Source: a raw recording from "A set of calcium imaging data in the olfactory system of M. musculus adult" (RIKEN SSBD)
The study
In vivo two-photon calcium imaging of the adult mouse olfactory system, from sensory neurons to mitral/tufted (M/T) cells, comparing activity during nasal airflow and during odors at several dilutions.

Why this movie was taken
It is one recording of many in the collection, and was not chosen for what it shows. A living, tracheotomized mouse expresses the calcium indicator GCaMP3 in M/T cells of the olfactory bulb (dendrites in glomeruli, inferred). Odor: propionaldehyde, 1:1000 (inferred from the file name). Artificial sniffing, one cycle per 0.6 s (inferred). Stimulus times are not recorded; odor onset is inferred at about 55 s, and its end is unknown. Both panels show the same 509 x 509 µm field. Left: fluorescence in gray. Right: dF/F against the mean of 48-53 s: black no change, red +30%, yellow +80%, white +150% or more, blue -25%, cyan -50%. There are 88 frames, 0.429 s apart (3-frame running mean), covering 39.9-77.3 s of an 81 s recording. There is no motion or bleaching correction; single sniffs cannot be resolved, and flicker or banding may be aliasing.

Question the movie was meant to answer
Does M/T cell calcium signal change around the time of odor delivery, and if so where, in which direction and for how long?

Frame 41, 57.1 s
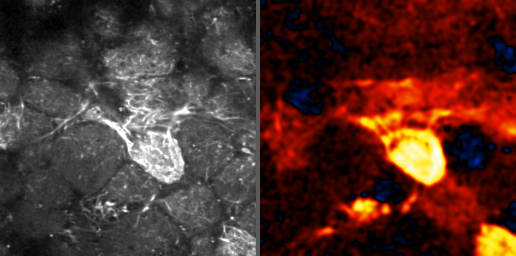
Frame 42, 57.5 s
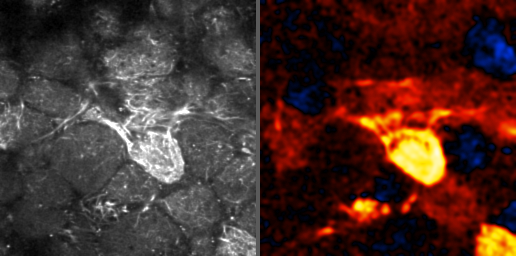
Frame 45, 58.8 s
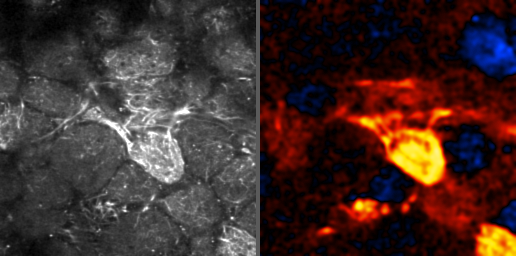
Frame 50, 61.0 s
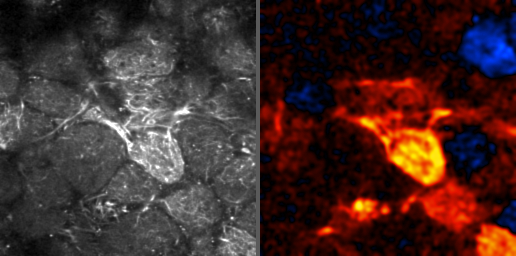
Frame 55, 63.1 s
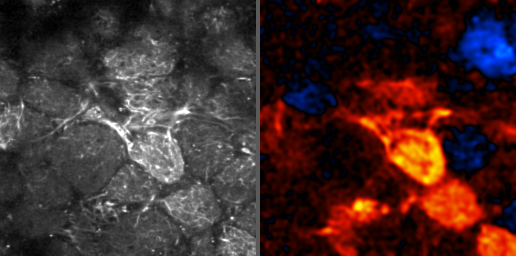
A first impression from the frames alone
Latency and persistence are ordered: the first compartments to respond shut off first, the last to respond shut off last. Seen: the oval rises at 55.4 s and collapses by 68.3 s. The polygonal glomerulus rises from about 57 s, peaks near 64 s and reaches reference near 73.9 s. The fine processes rise from about 60-62 s and are still raised at 77.3 s. The polygonal glomerulus shows no break when the oval collapses. Known: GCaMP3 decay is too fast to hold signal for 5-10 s, and nasal mucus enzymes can convert aldehydes to acids. Inference: the late group may follow a slowed or transformed stimulus, such as slow mucosal clearance, deposition in another nasal zone, or an accumulating metabolite like propionic acid, rather than weak affinity alone. Weak affinity would predict late onset but early offset. Persistent dendritic activity is the main alternative.

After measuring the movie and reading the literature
Some smell units start late and linger
In one field of one mouse's smell center, two neighboring structures respond to propionaldehyde slowly and stay active for seconds after faster neighbors shut off, in all three recordings, but "first on, first off" is not a rule for the whole field and its cause is untested.

Tests that would decide the cause (sensory axons, an odor trace, propionic acid, enzyme block) cannot be run on these files, and the general rule in the finding's title does not hold well. What holds is narrower.

At about 55 s, the inferred odor start, the oval glomerulus reaches half its peak by 56.2 s, adapts, and collapses around 67.4-68.3 s with its dendrites, the patch spot and the bottom-right glomerulus; this probably marks odor off. The polygonal glomerulus begins almost as early but climbs slowly, half-way at 60.1 s, and falls below half after 70.4 s. The fine processes are half-way at 62.7 s, fall below half after 73.0 s and are still raised at 77 s. This three-step order, in both rise and fall, appears in 3 of 3 recordings of the same field, and survives subtraction of weakly responding regions and a different baseline. Averaging and blur act on fractions of a second and a few micrometers, so they cannot create it. The excerpt does cut off the last decay.

The wider rule fails inside the groups. Across 13 compartments onset and offset correlate at 0.84-0.90, but within the 7 early ones at 0.40-0.61 and within the 6 late ones at 0.09-0.47. Early units ending anywhere from 56.2 to 67.8 s share one onset. One late unit is an off response and another jumps upward at odor end. A better description is a slow class beside fast, suppressed and off classes.

With inferred odor times, one time constant plus a delay fits both rise and fall: about 2.2-2.5 s for the polygonal glomerulus, 5-9 s for the fine processes, 0.3 s for the dendrite bundle. The fast units carry the same indicator, so neither its decay nor washout shared by all glomeruli explains the slow pair. A model with separate rise and fall fits slightly better, so a single slow filter is not proven.

The first reader was right that weak affinity alone predicts early offset. Slow sensory drive is my leading account (0.45): slow facilitating and prolonged glutamate input is published, and M/T calcium tracks it (PMC8059884). Sticky vapor, acid impurity and propionic acid made in the nose would look alike; the last is worth testing because acid-preferring, aldehyde-responsive glomeruli exist (PMC9352350). Bulb circuitry is nearly as likely (0.40), since neighbors are visibly suppressed and released.

The source paper was not readable. The response class is in print; what is left as new is slow rise and slow fall together, over seconds, to propionaldehyde, in one field of one preparation.

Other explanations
1. Bulb circuit (release from lateral inhibition as early units adapt, recurrent or persistent dendritic activity): about 0.40. For: the oval falls while the polygonal glomerulus climbs; triangular and right polygonal units rise as the oval collapses. Against: the core pair shows no upward step then.
2. Propionic acid made in the nose (a subset of slow sensory drive): about 0.10. For: acid/aldehyde/ester co-tuned glomeruli of like chain length respond to acids at 100-1000x lower concentration (PMC9352350); ex vivo mucosa forms ethanol from ethyl acetate, separable from control by extrapolation at 2.5 s (PMC6385289). Against: propionaldehyde metabolism was not found in the passages read; glomerular tuning here is unknown.
3. Acid impurity, or sticky vapor in tubing or mucus (also slow sensory drive): about 0.15. Predicts the same curves as 2.
4. Weak affinity alone with slowly rising concentration: about 0.05. Predicts late onset with EARLY offset; the core pair ends late.
5. Indicator, motion, bleaching, video processing: below 0.03.
6. Grouping effect: established for the field-wide 'law' (within-group rho falls to 0.09-0.61), but not for the core pair.
Items 2 and 3 lie within the 0.45 for slow sensory drive; about 0.07 is left for other causes.

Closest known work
PMC8059884 (opened, passages read), nearest: in mouse glomeruli, under one odor, glutamate input may be transient, sustained, slowly 'facilitating' (e.g. hexanoic acid), slowly returning to baseline after offset, or suppressed; M/T calcium matches; sorption or clearance suggested for odor differences in inhalation coupling. What is left as new: slow rise and slow fall together in the same compartments, over many seconds, to propionaldehyde, repeated 3 of 3. The passages read did not rank onset against offset.
PMC3578271 (opened, passages): off responses in juxtaglomerular neurons following odor end; like the right polygonal unit, other cell type.
PMC9352350 (opened, passages): acid/aldehyde co-tuning with acid preference in sensory maps; no such timing in passages read.
PMC6385289 (opened, passages): real-time nasal metabolism ex vivo; no bulb activity.
PMC3610170 (opened, passages): M/T GCaMP2; offset responses can follow sniff bursts; here sniffing is artificial (inferred).
PMC6826284, PMC4585128, PMC6397951, PMC5579037: not opened, search openings only.

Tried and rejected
The field-wide 'first on, first off' law: rejected as a rule; within-group rho 0.09-0.61 by compartment, 4-7 discordant pairs of 78. Haze and baseline as causes: order survives. Drift, duplicates, saturation: negligible. Raw-data processing: a 3-frame mean blurs time by about 0.4 s and a 4 um blur mixes edges, neither enough for 4-8 s lags in compartments tens of um wide; 4-fps-or-less sampling hides sniffs. The excerpt ends at 77.3 s, so the end of the fine processes is not seen, and one noisy spot is censored in 2 of 3 recordings. Color-decoded values compress amplitude, so gray was used. First ROI script stopped on a non-rising ROI, rerun in a check. Earlier last-above-half times differ from the contiguous ones (e.g. oval 63.1 versus 61.8 s; triangular half-rise 63.1 versus 67.8 s in recording 4) because noise or ramps cross half level more than once. Cannot be run here: sensory-axon imaging, odor concentration trace, propionic acid, enzyme block, dilution series, second animal.

